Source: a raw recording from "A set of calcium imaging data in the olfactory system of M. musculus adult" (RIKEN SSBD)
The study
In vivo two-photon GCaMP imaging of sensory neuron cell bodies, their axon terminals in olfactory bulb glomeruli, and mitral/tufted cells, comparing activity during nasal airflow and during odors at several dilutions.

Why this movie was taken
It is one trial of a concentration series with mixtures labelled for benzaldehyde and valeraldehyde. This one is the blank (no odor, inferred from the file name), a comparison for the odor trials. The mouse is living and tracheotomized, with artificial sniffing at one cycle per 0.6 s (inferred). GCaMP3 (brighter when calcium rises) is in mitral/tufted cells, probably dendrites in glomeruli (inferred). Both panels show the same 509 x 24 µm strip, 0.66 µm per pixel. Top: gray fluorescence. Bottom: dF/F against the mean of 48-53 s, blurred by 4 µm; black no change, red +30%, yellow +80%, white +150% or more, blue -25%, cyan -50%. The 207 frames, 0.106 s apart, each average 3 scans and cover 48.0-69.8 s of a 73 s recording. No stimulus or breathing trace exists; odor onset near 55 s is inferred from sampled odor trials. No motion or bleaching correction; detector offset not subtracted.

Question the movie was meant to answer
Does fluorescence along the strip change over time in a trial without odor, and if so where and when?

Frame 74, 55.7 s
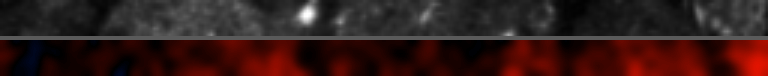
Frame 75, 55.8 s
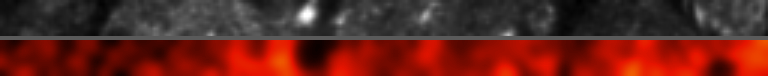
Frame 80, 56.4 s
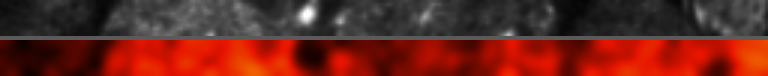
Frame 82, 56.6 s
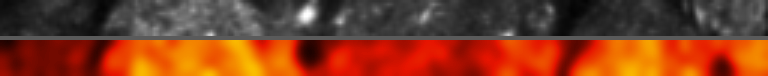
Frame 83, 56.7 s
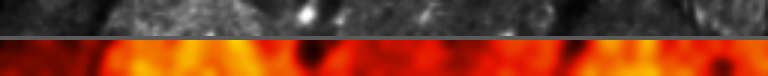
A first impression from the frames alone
A strong, domain-specific calcium rise lasting about 6 s in a trial meant to have no odor. Seen: the large domain and dim stretch climb past +50% by 56.6-56.7 s, stay raised for about 6 s and return to resting by about 62.3 s. Near-end tufts and those beyond the bright body gain far less. The borders of the rise match the raw domain borders, and the bright body stays flat. Inference: the start and end match the odor-trial timing in the notes, so residual odor in the line or an airflow change at valve switching probably drives specific receptor inputs. Either would make this blank a poor zero for the dilution series. A mechanical response of receptor neurons to a flow step would be the more novel reading.

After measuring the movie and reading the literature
Glomeruli respond during a supposedly odor-free trial
In the one trial we could open whose file name says no odor was given, patches of a mouse's smell center that also respond to odors brightened for about six seconds in the odor time window, so this blank is not a true zero; whether stray odor or a change in airflow caused it is undecided.

One blank from one mouse was available, its identity rests on a file name, and its flow, odor content and first 48 s were not seen. With that limit, the observation stands. From about 55.5 s the large domain, dim stretch and far end of the strip brighten by about 0.4 dF/F, peaking at 0.50 to 0.57, and return by about 62 s. Elsewhere in the same trial the large and dim regions change by 0.042 at most. The rise is in the gray panel too, follows the domains, peaks once per 0.6 s sniff, and comes without image shift. Blur may spread it into the bright body, but neither blur nor averaging could create it.

In 4 of 4 odor trials on the same strip a similar map appears in the same window (correlation 0.86 to 0.91). A nearly empty control map reaches 0.60 to 0.69, so the correlation is supporting evidence only. The blank response is not simply a small copy. The large domain is 1.9 to 2.6 times stronger in odors, but the stretch beside the bright body, the tufts and the mid stretch rise more in the blank than in any of the four odor trials.

The cause is untested, and the evidence divides. For a weak chemical stimulus: the first sniff is almost skipped (0.01 to 0.07, against 0.47 or more in 4 of 4 odor trials, whatever clock offset was used), the slow start resembles the dim stretch in the two benzaldehyde trials, and no late rebound follows. For a flow step: the sniff phase of the large domain and far end stays within 8 degrees of baseline, whereas all four odor trials shift it by 25 to 105 degrees, and modulation grows in all 8 regions, tufts included. The dim stretch does not agree: its shift of 19 to 29 degrees overlaps the 1:2700 benzaldehyde trial. The tufts' gain outlasts the event, so part of it is drift, and the rise does not follow the airflow-modulation map.

I put a weak chemical stimulus at about 50%, a flow step at 40%, and state change or artefact at the remainder. The first reader's inference that it is delivery-linked is supported by timing and map; neither of the two causes it offered is shown.

Rhythmic activity in deodorized air (PMC3027679) and incomplete odor clearance (PMC6597857) are known, and flow without phase shift is attributed to the likely source study (PMC12506969), which could not be opened. What is new is only this instance. Its use is practical: this particular blank should not be taken as zero for the series before repeated blanks with flow and odor records are seen.

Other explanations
1. Airflow or pressure step at valve switching, sensed mechanically or bringing in ambient odor. About 40%; inferred.
For: the phase result in 2 of 3 strongly responding regions; sniff modulation up in all 8 regions measured (x1.24 to x3.49), with tufts x1.49 against x0.49-0.93 in odors; extra rise in the tufts, mid stretch and region 86-96.
Against: the first sniff is nearly skipped; the rise map anticorrelates (-0.34) with the blank's own airflow-modulation map, and adding the mean airflow-modulation map to the odor map raised R2 by only 0.03-0.06; in the dim stretch the shift (-19 to -29 deg) overlaps Bz 1:2700 (-28 to -30); the tufts' gain persists after the event (0.086 against 0.091), so part is slow drift.
2. Spontaneous state change that happens to fall in the window. About 5%. The drift is for it. Against: drift maps correlate -0.19 to -0.54 with odor maps. Not excluded with one blank and 0-48 s unseen.
3. Motion, focus, display or baseline artefact. About 3%. Against: negligible shift, same rise in the gray panel, domain-bound, sniff-locked.
4. Central expectation or replay. About 2%; no evidence here.

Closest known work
Nearest opened: PMC6597857 (passages read). Same: two-photon imaging of mitral/tufted calcium with artificial inhalation; small transients just after odor ascribed to incomplete clearance; clean-air responses in 22/231 superficial tufted and 0/89 mitral cells. Differs: not a multi-second rise within a blank trial.
PMC3027679 (passages read): deodorized air gives rhythm-locked mitral/tufted activity in rats. Differs: electrophysiology, slow field rhythm not changed by flow without odor.
PMC12506969 (passages read): airflow drives bulb activity; summarizes Iwata 2017 as flow raising amplitude without phase change and odors shifting phase. Differs: deliberate flow, mainly inhibitory neurons.
PMC9352350 (passages read): glomeruli sensitive at picomolar to nanomolar levels; washing against inter-trial contamination. Plausibility only.
PMC7335155 (passages read): allows a baseline response to blank odor in fits.
PMC13116878 (passages read): airflow shapes basal glomerular activity.
Left as new: only that this blank in this public dataset holds such a response, with its size, map and phase.

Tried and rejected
- Motion, saturation and repeated frames: not the cause.
- Division by a dim baseline: rejected, absolute gray maps correlate 0.85-0.93 with odor maps.
- Color scale, 4 um blur, 3-scan averaging: the blur spreads signal into borders and the bright body and could inflate their +0.11 and smooth the map correlations; averaging blurs phase within a cycle equally in all trials. None can make a 6 s rise also present in the gray panel. The gray panel is itself lightly smoothed.
- Excerpting: 0-48 s is missing, so earlier events cannot be excluded.
- Map correlation alone as proof: weakened. A blank control map with almost no amplitude (66.6-69.6 minus 63-66 s, at most 0.03) still correlates 0.60-0.69 with odor maps; the circular-shift maximum is 0.70. The event's 0.86-0.91 exceeds these, but amplitude carries the claim.
- My earlier statement that odor responses are two to three times the blank: withdrawn. Over 55.8-61.2 s it holds at 1.9-2.6 times in the large domain and 1.5-2.5 in the dim stretch; the far end is 1.2-3.2, the ring 1.2-2.2, and 86-96 is smaller in odors.
- Early sniff-frequency fits drifted; a fixed 0.6 s clock was used afterward.

